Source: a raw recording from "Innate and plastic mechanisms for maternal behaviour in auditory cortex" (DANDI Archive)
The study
The authors image calcium in excitatory or inhibitory neurons of the auditory cortex of female mice while playing tones, pup distress calls and altered calls. They ask how much of the cortex's sensitivity to pup calls is innate and how experience with pups and oxytocin shape it.

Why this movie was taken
It is one of many recordings made at successive stages of co-housing, to compare responses to different sounds. This virgin female (C57BL/6), housed with a mother and litter, had just begun to retrieve pups. Pitch-shifted versions of a pup call were played; the label suggests call j1a, listed as non-prototypical, with shifts probably in semitones. Sound times are not stored. Two-photon imaging in vivo, one grey panel: a calcium indicator (type not recorded) in inhibitory neurons, brighter when calcium rises with firing. The clip is 230 frames, about 0.26 s apart, 0 to 58.62 s, from raw frames 705-938 of 980. A centred running mean of 5 frames (1.3 s) and slight spatial smoothing blur brief events; contrast is fixed. Fine flickering grain is photon noise. Motion and bleaching are not corrected. Scale not recorded; the picture may be rotated or mirrored.

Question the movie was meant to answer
Do inhibitory neurons change brightness while pitch-shifted pup calls are played, and if so, which cells and when?

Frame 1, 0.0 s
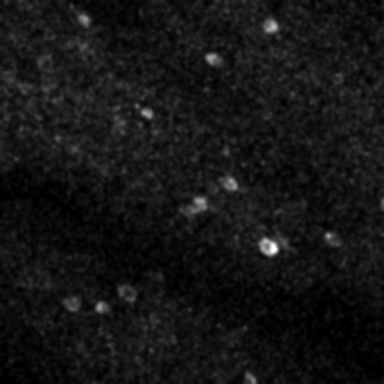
These are inhibitory interneurons in the auditory cortex of a living virgin mouse that has just begun retrieving pups. Only about a dozen or so scattered cell bodies carry enough indicator to stand out, as expected for GABAergic cells, which in mouse cortex make up roughly a fifth or less of the neurons; the excitatory cells they contact are presumably here too, but unlabelled. Sound reaches this circuit through thalamic and local excitatory input. When an interneuron fires, calcium enters through voltage-gated channels, the indicator brightens, and GABA release restrains neighbours, shaping which call features drive the cortex. Shifting a call's pitch probes how tightly these cells are tuned to its frequency, and whether maternal experience alters that tuning.

Several cells show a bright rim around a dim centre, meaning the indicator fills the cytoplasm and is largely excluded from the nucleus, a sign of healthy expression. One neuron far outshines the rest, with a fainter partner or process beside it. It may be firing now, or simply hold more indicator; one frame cannot say. Weak haze between somata is probably neurites and out-of-focus cells, and the dark bands are probably vessel shadows. The clip starts late in the recording, so sounds may already have been played, and this is not necessarily a silent baseline.

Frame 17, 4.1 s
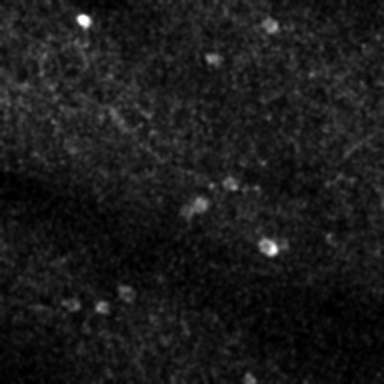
One interneuron, near the edge of the field, probably fires a burst at the end of this interval. After a small bump near 2 s it is modest again at 3.3 s, then by 4.1 s rivals the brightest cell, more than doubling its signal within a second. Such a steep rise with an unchanged outline fits calcium entering with a run of spikes; the running mean blurs the true onset.

Fine beaded threads, probably dendrites or axons, emerge in the neuropil around it over the same second, as expected if local excitation drives labelled neurites as well as the soma. The small interneuron lying among them had already dimmed to a sliver by about 2 s, but it keeps its place and the spots beside it, so falling calcium is the simpler reading. The tissue barely moves sideways, and the ring-shaped cells look the same; a slight depth shift cannot be ruled out. The brightest neuron hardly changes, favouring high indicator content or sustained activity. Whether a call triggered the burst is not recorded.

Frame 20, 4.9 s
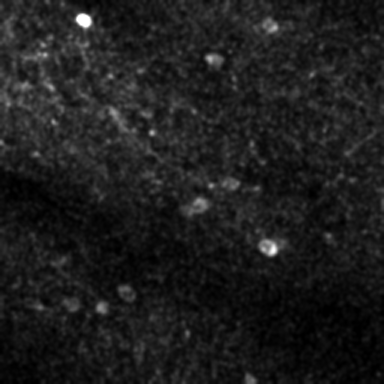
The interneuron near the edge of the field keeps its calcium high, and labelled neurites across much of the field brighten with it, most strongly on its side, where the neuropil gains more than half again of its earlier level. The soma clips the display, so any further rise is hidden; sustained firing or slow indicator decay could both hold it there, and the running mean stretches it further.

Short threads, bead-like spots and one long oblique process all strengthen together by 4.9 s. These are probably varicose dendrites or boutons of labelled interneurons, filling with calcium as local input or spiking increases, though none can be traced convincingly to the active cell. Nearly everything that changes gets brighter and almost nothing is lost, which fits shared activation better than a new optical section. The soma near the central pair does look fainter and broader, so a small depth shift may add to it.

In another recording from this mouse with shifted calls, the neuropil flashes about every 10.2 s, and this rise falls at the same point of that cycle counted from the recording's start. A call is therefore a plausible trigger, but its time is not stored.

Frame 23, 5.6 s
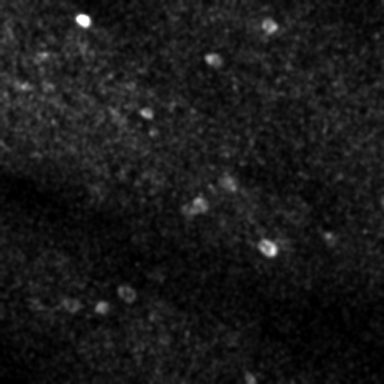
The neurites begin to lose calcium while a second interneuron takes it up. From 4.9 to 5.6 s the beaded threads and the long oblique process sink toward the haze, and the small soma lying among them brightens to about twice its level, regaining a compact body at the place where its faint trace had stayed. A delay of about a second after the neuropil surge could mean that this cell is recruited late, through slower input or release from inhibition; both are guesses. A depth shift could also trade neurites for a soma, but the ring-shaped cells and the brightest neuron keep their outlines, so movement is the weaker account.

The interneuron near the edge still saturates the display, so its calcium remains high after the threads have started to fade, as slower clearance from a soma or continued firing would produce. Whether a call drove the sequence remains unknown.

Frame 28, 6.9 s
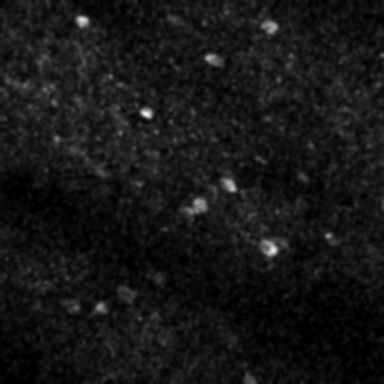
The interneuron near the edge of the field is clearing its calcium: its soma stops clipping near 6.4 s and goes on dimming to 6.9 s. A decline over one to two seconds after a burst, with the outline unchanged, is what calcium extrusion and indicator unbinding would give, lengthened a little by the running mean. The neurites around it dim over the same seconds, so the whole local event is decaying.

The small soma in the neuropil behaves differently, brightening until about 6.4 s and then levelling off, a peak more than a second after that of the edge cell. Its rise of several-fold in a stable outline is best explained by its own firing. The soma near the central pair strengthens too and one or two faint cell bodies appear, so several interneurons are gaining calcium as the first cell loses it. A small change of depth may contribute to the altered look of the cell near the central pair, but would not order the cells in this way. No sound time is available to link the sequence to a call.

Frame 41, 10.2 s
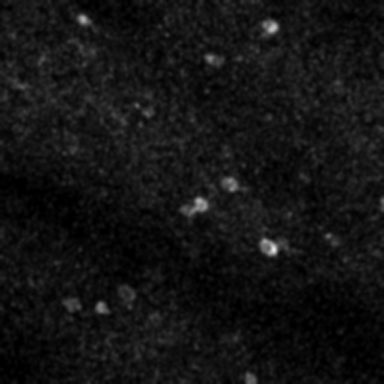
Activity runs down across the field. The small interneuron in the neuropil loses most of its signal, halving in about two seconds from its 6.4 s peak and dwindling to a faint, irregular patch with a small spot beside it. Calcium clearance after a spell of firing fits this pace. The spot and the faint patch stay where they were, so its soma has probably dimmed in place, although a slight depth shift cannot be excluded.

The edge interneuron dims until roughly 9.2 s with only a small rebound near 10 s, and nearby neurites fade with it. The soma near the central pair peaks close to 8 s and then declines, showing a more hollow centre. Almost every cell that changes gets dimmer, as a shared fall in firing would produce. The brightest neuron stays bright, arguing against rapid field-wide bleaching. No new shared response to sound is evident.

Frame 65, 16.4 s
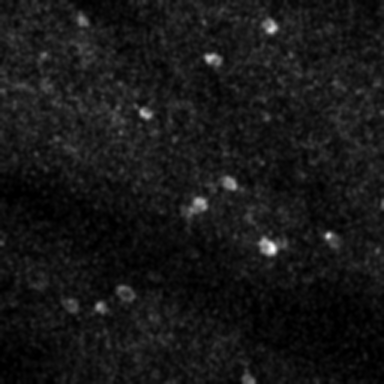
The small interneuron in the neuropil slowly regains calcium, probably through gradually mounting firing. It almost vanishes near 11.3 s, then climbs for about four seconds to a compact soma at 16.4 s, several times brighter. Its position, and the process-like spot beside it, are the same at both ends, so the soma need not have left the optical section. A single burst would rise faster; repeated spikes or slowly growing input would give this ramp.

Other interneurons recover in the same seconds: the soma near the central pair more than doubles after 12.5 s, the cell beyond the brightest neuron and one compact soma brighten steadily, and a faint cell body appears near the ring-shaped soma at 14.3 to 15.4 s, then fades. Almost nothing dims meanwhile. This favours a shared rise in drive, for example from arousal or sound, over a change of depth, which should cost some cells their focus. The edge interneuron that burst earlier stays low throughout, so recruitment is selective. Without sound times, no call response can be assigned.

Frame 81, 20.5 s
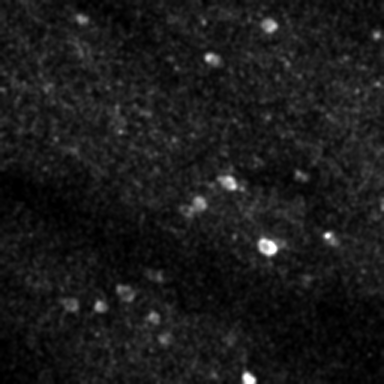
Many interneurons switch on together at the end of this interval, most simply because a common input excites them. The small interneuron in the neuropil first halves within about a second of 16.4 s, as calcium clears, and several somata dip around 18.4 to 19.2 s. From about 19.5 s the cell beyond the brightest neuron, the soma near the central pair and the brightest neuron itself all brighten, and dim cell bodies emerge in separate places, including two below the ring-shaped soma. Almost nothing dims.

The strongest rise is in a soma cut by the field's edge, on the opposite side from the edge cell that burst near 5 s: it more than triples within a second and clips the display by 20.5 s. The earlier edge cell stays dim, so a different group is engaged this time.

The tissue slides sideways during the rise, by about a twentieth of a soma's width. Some depth change may accompany it, but the cells keep their outlines. A movement of the mouse with a surge of arousal could explain both; no sound response can be assigned.

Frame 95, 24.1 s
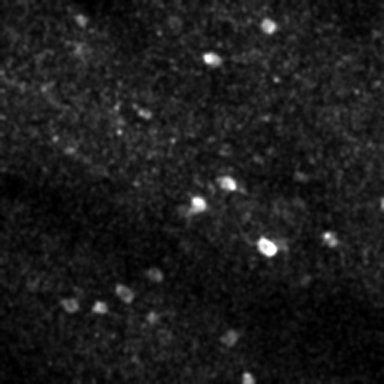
The shared activity continues, but its make-up changes as individual interneurons rise and decay at different times. The soma cut by the field's edge stops clipping near 21.8 s and has lost nearly half its peak signal by about 23 s, a decay of the kind calcium clearance gives. The soma near the central pair stays at or near saturation. Of the two dim bodies below the ring-shaped soma, one has gone and the other dims and then recovers, while another faint soma gains an outline.

One central interneuron brightens in two steps, to about 21.8 s and again to a clipped peak near 24 s, and a separate compact soma rises with the second step. The small interneuron in the neuropil also returns, to a narrow soma by 24.1 s with its spot beside it. Stepwise rises in a fixed outline fit renewed spiking. The brightest neuron clips the display, so its apparently shrinking dark nucleus is partly display saturation and says little about depth. Neuropil haze peaks around 24 s as well, consistent with common excitation; no sound can be assigned.

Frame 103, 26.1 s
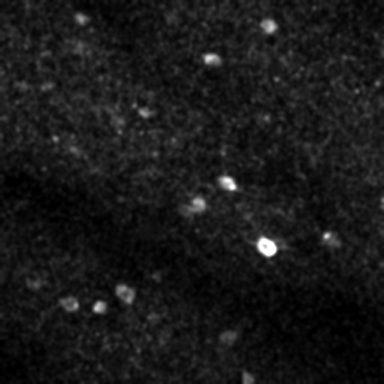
The central interneuron clears its calcium, losing nearly half its brightness between 24.3 and 26.1 s while the soma just beyond it stays at saturation. Its faint neighbour does not rise as it falls, so this is no exchange between two stacked cells; a cell-specific decline over about two seconds fits the end of a firing bout. A separate compact soma fades on the same course, and the dim bodies near the ring-shaped cell fall back as well.

Other interneurons are still gaining calcium. Both cells of the ring-shaped pair brighten by more than a third as rims around their dark nuclei, the brightest neuron stays clipped, and the small neuropil interneuron peaks near 25.1 s before weakening. Firing is thus being redistributed among labelled cells, perhaps because interneuron subtypes differ in input or in how long they sustain spikes, which these frames cannot tell.

The tissue wobbles sideways and back around 25.3 s, so small changes of focus may be mixed in. No call response can be assigned.

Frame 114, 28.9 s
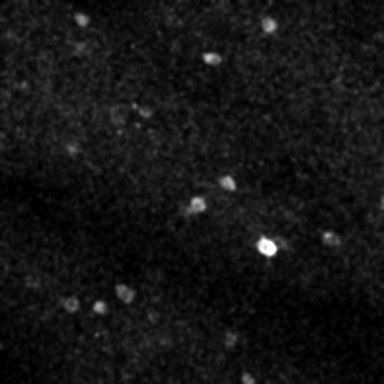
The interneurons share one more brief rise and then fall quiet together. Around 27.4 to 28 s the cell beyond the brightest neuron regains about 40 per cent, one of the ring-shaped pair reaches its brightest so far, and the compact cell between the pair and several others brighten slightly. The neuropil haze peaks at the same time. Rises in scattered cells and neurites within a second of each other fit a common excitatory input or a change of state better than separate spike bursts.

By 28.9 s most of these cells have dropped again. The bright interneuron just beyond the central one declines from near saturation to a moderate level, as calcium clearance after long firing would produce, and the haze thins with it. The small neuropil interneuron weakens into a faint rim with its spot still beside it, so it has dimmed in place. Losses greatly outnumber gains across the interval, arguing for less firing rather than a new depth, although small focus changes remain possible. No sound time links this to a call.

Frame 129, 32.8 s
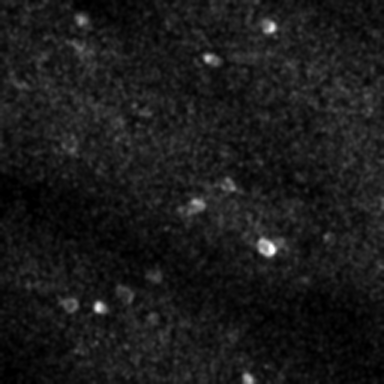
The interneurons first lose calcium together, then a smaller group regains it. Until about 31 s nearly all the visible somata dim: the cell on the far side of the brightest neuron falls to a small spot, the brightest neuron loses much of its saturation so that its dark nucleus shows, and the soma beyond the central one shrinks to a hollow outline. Almost nothing brightens. Such a one-sided loss fits a field-wide fall in firing; sliding to another depth should have brought other cells into view.

From about 30.5 to 31.5 s the pattern turns. Three well-separated compact somata, one of them cut by the field's edge, brighten steadily to 32.8 s, the neuropil haze strengthens, and a faint soma near the ring-shaped cell appears. Their outlines change little, so common excitatory input reaching somata and neurites is the likeliest cause. The small neuropil interneuron and the soma beyond the central one stay low, so only part of the labelled population is recruited. Without sound times, no call response can be assigned.

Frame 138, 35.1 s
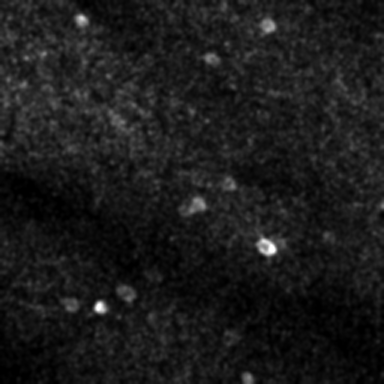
The shared rise crests near 33.5 s and breaks up, while a different interneuron begins to fire. Two well-separated somata, one cut by the field's edge, peak at about 33.5 s and lose much of their gain by 35.1 s, at a pace suiting calcium clearance. The compact soma between the two ring-shaped cells clips the display from about 33 s and declines more slowly, so its spiking probably lasted longer. One of the ring-shaped cells and a faint soma near them rise and fall with the first two. The neuropil haze away from the edge crests at the same moment, as common excitation would predict.

From about 34.6 s the interneuron near the edge that burst around 5 s brightens again, and by 35.1 s the neuropil on its side gains granular spots and short threads. Calcium is probably rising in those neurites, because soma and surrounding neuropil increase together, as in that earlier burst. A slight depth change cannot be excluded. No sound time is available to assign either event to a call.

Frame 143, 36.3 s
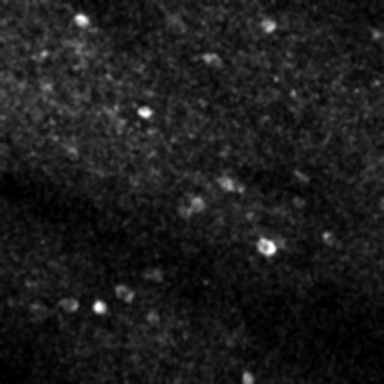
The interneuron near the edge and the neuropil around it fire together again, and the small neuropil interneuron follows. The edge soma clips the display from 35.3 s and peaks near 35.8 s, while beaded neurites on its side brighten by about half; neuropil elsewhere hardly changes, so the drive is local. The neurite pattern closely resembles that at 4.9 s, as if the same dendrites and axons were recruited.

The small soma starts rising at about 35.6 s and saturates by 36.3 to 36.4 s, once more trailing the edge cell by about a second. A tissue shift could repeat too, but the somata keep their outlines and gains outweigh losses, so calcium entry in a fixed order is the better account. A delayed input or release from inhibition might set the lag.

The two events lie about 31 s apart, three turns of the 10.2 s cycle on which neuropil flashes in another recording from this mouse, and at nearly the same point of it. A call response is therefore probable, though sound times are not stored. The compact cell between the ring-shaped pair stays bright.

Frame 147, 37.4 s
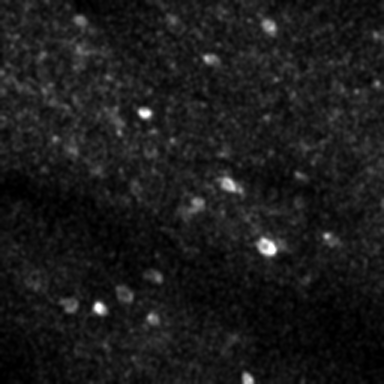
Activity passes from the edge interneuron to a wider group. The edge soma fades from near saturation at 36.3 s to a dim body by 37.4 s, halving in about a second as calcium clears, and the neuropil on its side dims with it. The small soma within that neuropil peaks near 36.9 s and is still saturated at 37.4 s, so its firing outlasts that of the edge cell.

Meanwhile the soma near the central pair nearly triples, the one cut by the opposite edge rises by more than half, the compact cell between the ring-shaped pair regains saturation after a dip, and dim bodies near that pair and beyond the brightest neuron become clear. Several cells rising within a second suggests common excitation spreading after the local burst, perhaps from the circuit itself or from arousal. The earlier burst near 5 s was likewise followed by the small soma and the one near the central pair, in the same order. A small shift in depth could sharpen some of these cells but does not readily explain the sequence. Sound times are not stored.

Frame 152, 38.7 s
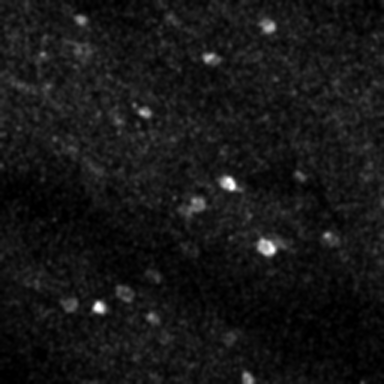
The wave of activity ebbs. The small interneuron in the neuropil falls from saturation at 37.4 s to a moderate level by 38.7 s, keeping its compact outline and position, so its calcium is probably clearing after a burst. The small spot at its edge, seen whenever this soma is dim, becomes visible again as the glare of the soma recedes; it need not mean that the cell has moved.

Other cells follow. The soma cut by the field's edge, the cell beyond the brightest neuron and the dim bodies near the ring-shaped pair all weaken, and the neurites around the small soma lose their specks. The soma near the central pair holds near saturation, and the compact cell between the ring-shaped pair stays bright, so these two either fire longer or clear calcium more slowly. Losses far outnumber gains, fitting a shared fall in firing after the preceding rise. The persistence of the brightest cells argues against rapid field-wide bleaching. No new rise marks a further response.

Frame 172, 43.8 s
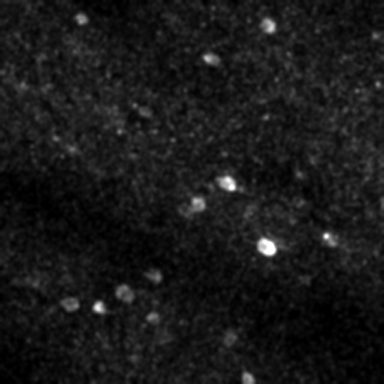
The small neuropil interneuron completes its fall in calcium while other interneurons pulse together twice. The small soma keeps dimming, pausing near 40 s, and from about 41.5 s stays as a faint oval in the same place with its spot beside it, as expected of indicator emptying after firing.

The cell beyond the brightest neuron dips near 39.4 s, recovers at 41 s, dips again near 42 s and is bright once more at 43.8 s. The compact cell between the ring-shaped pair and a dim body near it share the first of these rises; the dim body, the brightest neuron, one of the ring-shaped pair and another distant soma share the second. Matching rises in cells this far apart point to a common input, such as local excitation or arousal. The compact cell brightens far less in the second, so recruitment differs from pulse to pulse.

The tissue wobbles slightly sideways near 41.2 s, so focus may add to the first pulse, and movement of the animal might accompany it. Without sound times, neither pulse can be tied to a call.

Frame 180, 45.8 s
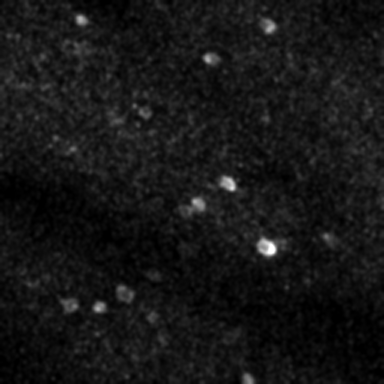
Several interneurons lose calcium together as the pulse near 44 s dies away. The cell beyond the brightest neuron fades fastest, dropping mostly between 44.0 and 44.8 s to a faint smear, and the dim cells around the ring-shaped pair sink toward the haze. The bright central soma and the brightest neuron decline more gently. Almost nothing brightens, and the somata keep their outlines, so falling excitation across the group is more likely than a slide to another depth.

The small neuropil interneuron looks like a thin ring around a dark centre by 45.1 to 45.8 s, with its spot beside it. Its middle therefore lies in the optical section and yet stays dim, which fits a cell with little calcium whose indicator is excluded from the nucleus. The compact cell between the ring-shaped pair keeps dimming with its outline intact, probably as calcium clears after its long bright spell. No soma shows a convincing rise.

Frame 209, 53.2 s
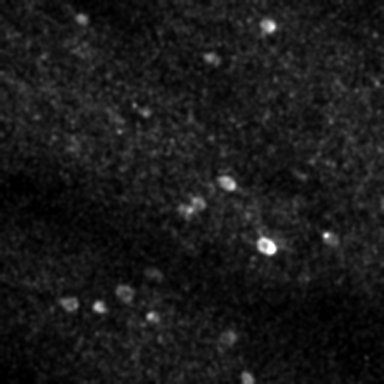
The interneurons drift into a quiet spell and are then reactivated together. From 45.8 s most somata dim; the one just beyond the central pair sinks to a faint body by about 51 s, and the compact cell between the ring-shaped pair settles low, as calcium clears with little new firing. From about 52.0 s they rebound within roughly a second: that soma recovers most of its brightness, the cell beyond the brightest neuron regains its bright spot, dim bodies around the ring-shaped pair reappear, and both ring-shaped cells, the compact cell and the faint member of the central pair all gain. Brightened area exceeds dimmed area many times over, so a shared burst is more likely than refocusing.

One cell opposes the rest. The brightest neuron's partner, most distinct near 51 s, fades as the others rise. It might be inhibited by them, since many interneurons contact one another, or be lost through a small shift.

The tissue does move slightly sideways during the rebound, so a body movement with arousal is a plausible trigger. No call response can be assigned.

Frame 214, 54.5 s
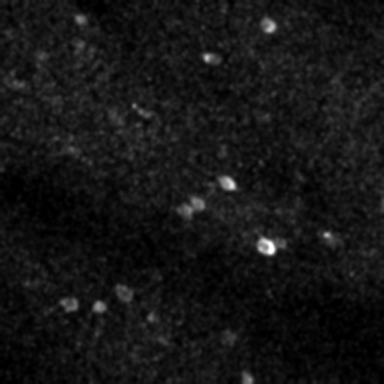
The shared burst fades. The cell beyond the brightest neuron loses about a third of its signal, mostly after 54.0 s, the compact cell between the ring-shaped pair weakens, a dim soma near them nearly vanishes, and the neuropil haze thins. Falls of this size within about a second, in cells that keep their outlines, fit calcium clearing after a short bout of firing. The soma just beyond the central pair peaks near 53.8 s and stays bright, so its calcium is held up longer.

The brightest neuron's faint partner returns from about 53.8 s and is distinct by 54.5 s. It has thus moved opposite to most of its neighbours both ways, which would suit a cell inhibited while the others fire, although a small depth change could also hide and reveal it. No soma shows a new whole-cell rise, so no call response can be assigned in this interval.

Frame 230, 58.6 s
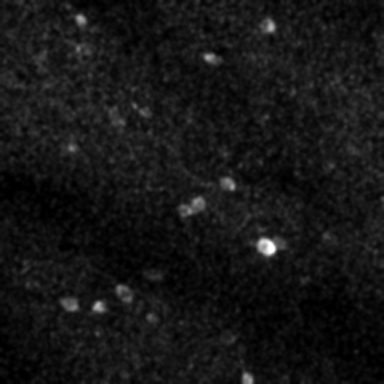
The edge interneuron that burst near 5 and 36 s fires again, more weakly. It doubles between 55.0 and 56.1 s, the neuropil on its side brightens slightly at 55.8 s, and it has lost about half its gain by 57.3 s. This timing again fits the 10.2 s cycle of neuropil flashes in another recording from this mouse, but the small neuropil soma barely follows, so the response, if it is one, is partial.

Elsewhere calcium keeps falling. The soma just beyond the central pair fades until about 57.9 s, as clearance after its long bright spell would give, then turns up slightly, and the cell beyond the brightest neuron becomes a trace. From about 57.6 s a faint soma near the ring-shaped pair, one of that pair, the compact cell and the soma cut by the field's edge start to rise together, so another shared increase may be beginning as the clip ends.

Interneurons clearly change brightness in this clip, mostly with stable outlines, and some probably respond to calls; small movements remain mixed in, and sound times are missing.

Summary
Inhibitory interneurons in auditory cortex receive thalamic and local excitation. When they fire, calcium enters, the indicator brightens, and the GABA they release restrains neighbouring cells. Here about a dozen labelled somata lie in faint neuropil, and several show dark nuclei.

Two kinds of event stand out. An interneuron near the field's edge brightens about threefold with the neuropil around it, peaking near 5 s and 36 s, and weakly near 56 s; after the two strong events a small neuropil interneuron follows by about a second. In other episodes many scattered somata rise together, near 20 to 24, 27.5, 33.5, 37.5, 41, 44 and 53 s, and then fade over a few seconds.

Most of these changes look like calcium. Outlines and positions largely hold, and in most episodes nearly all changing cells move in the same direction, whereas a change of depth should trade some for others. Somata also change intensity relatively little with displacements of a few microns (PMC7318612). Small movements are present, up to about a tenth of a soma's width sideways, so some focus change is mixed in. The brightest neuron remains prominent, arguing against strong bleaching.

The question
Yes, interneurons change brightness: the edge cell near 5, 36 and 56 s, the small neuropil cell near 6.4, 16.4, 25 and 37 s, a soma cut by the opposite edge near 20.7 s, and the compact cell between the ring-shaped pair from about 33 to 44 s with dips.

Whether calls cause this is only inferred. In another recording from this mouse with shifted calls, the neuropil flashes about every 10.2 s; in five of six recordings examined, including this one, average brightness peaks at the same point of that cycle counted from the start. The edge cell and its neuropil rise at this point near 5, 36 and 56 s but hardly near 15, 25 or 46 s, perhaps because pitch shifts differ. Within this clip alone the cycle is not decisive. The shared somatic rises do not keep to it. Sound times are missing, so which shift was played is unknown.

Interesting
1. The edge interneuron and the surrounding neurites may be selective for some pitch shifts. The two strong events are three cycles apart and recruit a similar neurite pattern. Confidence is moderate that they are evoked by sound, low that they are selective. Stored sound times and repeated trials would test it.

2. Scattered interneurons brighten together several times, sometimes with slight tissue movement. Body movement and arousal influence activity in auditory cortex (PMC13326863), and could drive these waves. Confidence is moderate that they are shared activity, low on the cause. Pupil and whisker tracking with a calcium-independent reference label would separate state from focus.

3. The small neuropil interneuron trails the edge cell by about 1.1 to 1.3 s at peak, twice. Release from inhibition or a slower input could produce this. Confidence is low, since it also brightens near 16 and 25 s without the edge cell. Subtype staining and paired recordings would test it.

